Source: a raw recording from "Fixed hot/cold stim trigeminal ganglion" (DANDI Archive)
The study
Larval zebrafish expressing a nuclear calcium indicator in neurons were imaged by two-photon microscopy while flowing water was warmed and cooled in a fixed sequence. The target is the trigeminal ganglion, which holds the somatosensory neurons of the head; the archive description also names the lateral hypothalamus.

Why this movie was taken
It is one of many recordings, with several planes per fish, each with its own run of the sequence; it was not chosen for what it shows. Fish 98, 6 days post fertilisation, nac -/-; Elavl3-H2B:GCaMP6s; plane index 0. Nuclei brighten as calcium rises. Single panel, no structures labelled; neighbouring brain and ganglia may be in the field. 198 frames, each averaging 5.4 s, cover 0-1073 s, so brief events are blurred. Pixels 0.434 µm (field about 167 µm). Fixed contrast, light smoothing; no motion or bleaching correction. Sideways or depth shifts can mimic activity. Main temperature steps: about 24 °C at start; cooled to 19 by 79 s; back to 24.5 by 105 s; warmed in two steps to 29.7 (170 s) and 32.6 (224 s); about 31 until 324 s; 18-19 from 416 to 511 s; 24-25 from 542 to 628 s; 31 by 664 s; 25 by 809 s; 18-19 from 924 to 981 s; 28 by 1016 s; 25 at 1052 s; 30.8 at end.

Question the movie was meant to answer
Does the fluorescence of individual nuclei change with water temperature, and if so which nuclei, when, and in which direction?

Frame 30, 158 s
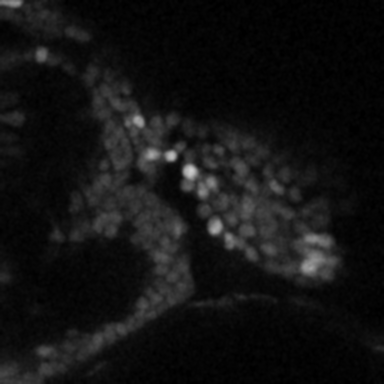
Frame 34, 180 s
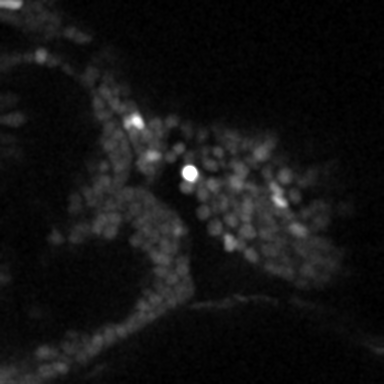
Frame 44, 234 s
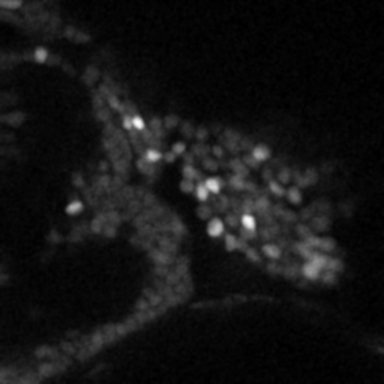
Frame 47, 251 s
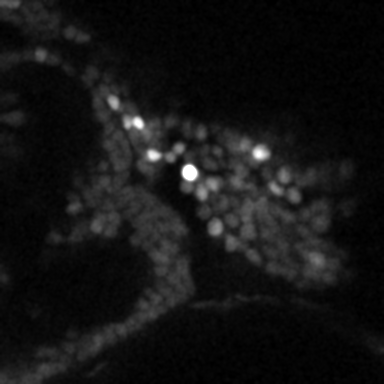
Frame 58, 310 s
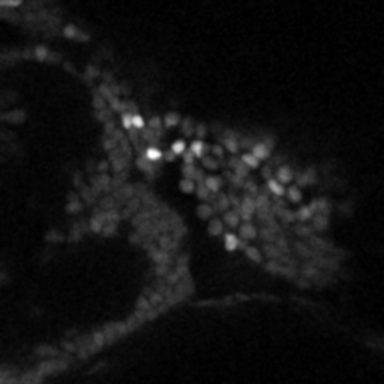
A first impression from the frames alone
A heat-permitted neuron produces all-or-none plateaus at quasi-regular spacing. The frames show a nucleus at one position going from dim to saturated within about one frame, staying there for roughly 20-45 s, then switching off. This happens four times, starting near 158, 245, 321 and 719 s. The first three onsets are about 87 and 76 s apart, although the water was being warmed, settling near 31 °C, and beginning to cool respectively. The fourth comes about 70 s after the second warming began. A weak event at the same position around 534-550 s accompanies rewarming to about 24 °C. Inference: heat may allow a slow intrinsic cycle, with burst end and spacing set by the cell (channel inactivation, calcium-activated potassium current, pump activity) and not by the water. Three intervals cannot prove rhythm, and display saturation may hide graded amplitude.

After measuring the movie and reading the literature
One ganglion cell's long bursts ignore water temperature
One nucleus at the edge of a larval zebrafish's trigeminal ganglion switches on for about half a minute four times, always in warm water, but what is probably the same nucleus also switches on in 18-25 °C water in two later runs (5 of 7 times), so neither a need for warmth nor a steady rhythm is supported.

What limits this report comes first: it concerns one nucleus in one fish, its identity across depths rests on position, and no test of cause was possible.

The events are real. A nucleus on the brain-facing edge of the ganglion goes from dim to clipped within one or two 5.4 s frames, stays bright for about half a minute and switches off, at 157, 245, 321 and 718 s. Position and footprint are constant and the dim nucleus is seen in between. Display clipping flattens the tops. Amplitudes recovered from the unclipped rim are similar in all four, and decay is mostly 3-10 s, so the cell was repeatedly driven throughout. Averaging 13 raw frames, smoothing and a slow nuclear indicator could merge a train of short bursts into what looks like one plateau, so continuous firing is not shown. There is no depth projection, but a single plane can mix stacked nuclei. Smaller events exist, so 'all-or-none' is too strong.

Rhythm is not supported: similar first intervals arise in about a fifth of random placements. Heat permission looks good in this movie, 4 of 4, and fails in the next. The same pattern of nuclei is found in planes 2 and 3 of the same fish, and the nucleus at that place starts bouts in plane 2 at 27.4, 18.3, 18.3 and 19.4 °C, staying silent in both warm holds, and in plane 3 at 30.0, 25.1 and 30.7 °C. So 5 of 7 bouts outside this movie begin at or below 28 °C.

Is it the same cell? As a control I matched other active cells in the same way. From plane 0 to 2 they kept their responses better than mismatched pairs (median correlation 0.44 against 0.11); from plane 0 to 3 the margin was smaller (0.37 against 0.21). The method works on average but not for every cell. The target itself correlates at only 0.23 and 0.44, which fits changed timing or a different neuron. I put identity at about 75% and 65%.

Other evidence against my reading: a warm bias may remain (6 of 11 onsets above 28 °C, p 0.08; 7 of 11 above 27 °C, p 0.05); two onsets nearly coincide between runs; and more cells than usual rise at all four onsets, with tissue shift raised at several, so movement or another outside trigger is possible.

I favour, at 55%, a neuron with bouts that water temperature does not time. That timing is not set by the water is the supported part of the first reading; heat gating and a cycle are not, and an intrinsic mechanism is untested. The record reports no such cell. The nearest paper opened models bursting cold endings. The use is cautionary: one run can mislabel a bursting cell as thermal.

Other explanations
1. Different, stacked neurons at one position in different planes, about 22%. The plane 0 cell could then be a true warm cell. For: some matched ROIs change response (4 of 27 have r below 0.1, planes 0-2; 6 of 28, planes 0-3); depth spacing unknown. Against: same local pattern and companion; the nucleus directly above keeps its response (r 0.44 and 0.57).
2. Externally triggered bouts (own movement, flow, touch), about 12% as a full alternative; it may also trigger the favoured bouts. For: 14-20 ROIs rise at each of the four plane 0 onsets, above the 90th percentile of 13; 7 of 11 onsets at or above the 68th percentile of frame-to-frame shift, two at 95-97. Against: others at 8, 38 and 56. Behaviour not recorded.
3. Temperature band-pass, or rebound from peak heat, about 5%. For: a 28.2-30.6 °C window fits plane 0 best (F1 0.73 against 0.63 for a simple threshold). Against: null p 0.08; fails in plane 2.
4. Heat-permitted slow oscillator (first reader), about 4%. For: 4 of 4 plane 0 onsets at 28.6-31.3 °C. Against: plane 2; intervals 289, 517, 22 s and 338, 98 s.
5. Artefact (sideways shift, splice, saturation alone), about 2%.

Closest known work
Nearest opened: PMC4591370 (passages), a model of mammalian cold-sensitive nerve endings. Same: a thermosensory ending with its own slow conductance cycle and bursting at steady temperature. Differs: regular, cold-promoted bursting in nerve endings. Left as new: half-minute irregular bouts in one probable trigeminal neuron of one fish, not fixed to temperature.
PMC7272120 (opened, passages): mouse warm-coding C-fibres, graded rises in firing or loss of cool-driven firing. Same: primary afferents and small thermal steps. Differs: passages read show no self-ending bouts.
PMC12633415 (opened, passages): GCaMP6s imaging of larval zebrafish trigeminal neurons at 23-25 °C with drugs. Same organism and ganglion. Differs: no temperature sequence; passages read mention no bouts.
PMC12140901 (not opened; abstract seen): clustered firing in injured mouse dorsal root ganglion, adjacent cells together.

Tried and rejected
Sideways motion; slow indicator decay behind a clipped top; regular intervals; threshold and band-pass. A second cell near x 256, y 215 bursts repeatedly in planes 3 and 4, irregularly (plane 4 intervals 60, 22, 27 s), but its cross-plane match is off by about 7 px, so it is not counted. The plane 4 signal at the target's expected place is not counted, because its match is ambiguous. Corrected from my first version: I had discounted the raised number of co-rising ROIs at the four onsets; it counts for an external trigger. Not possible here: constant-temperature hold, behaviour, raw unclipped frames, volume imaging.

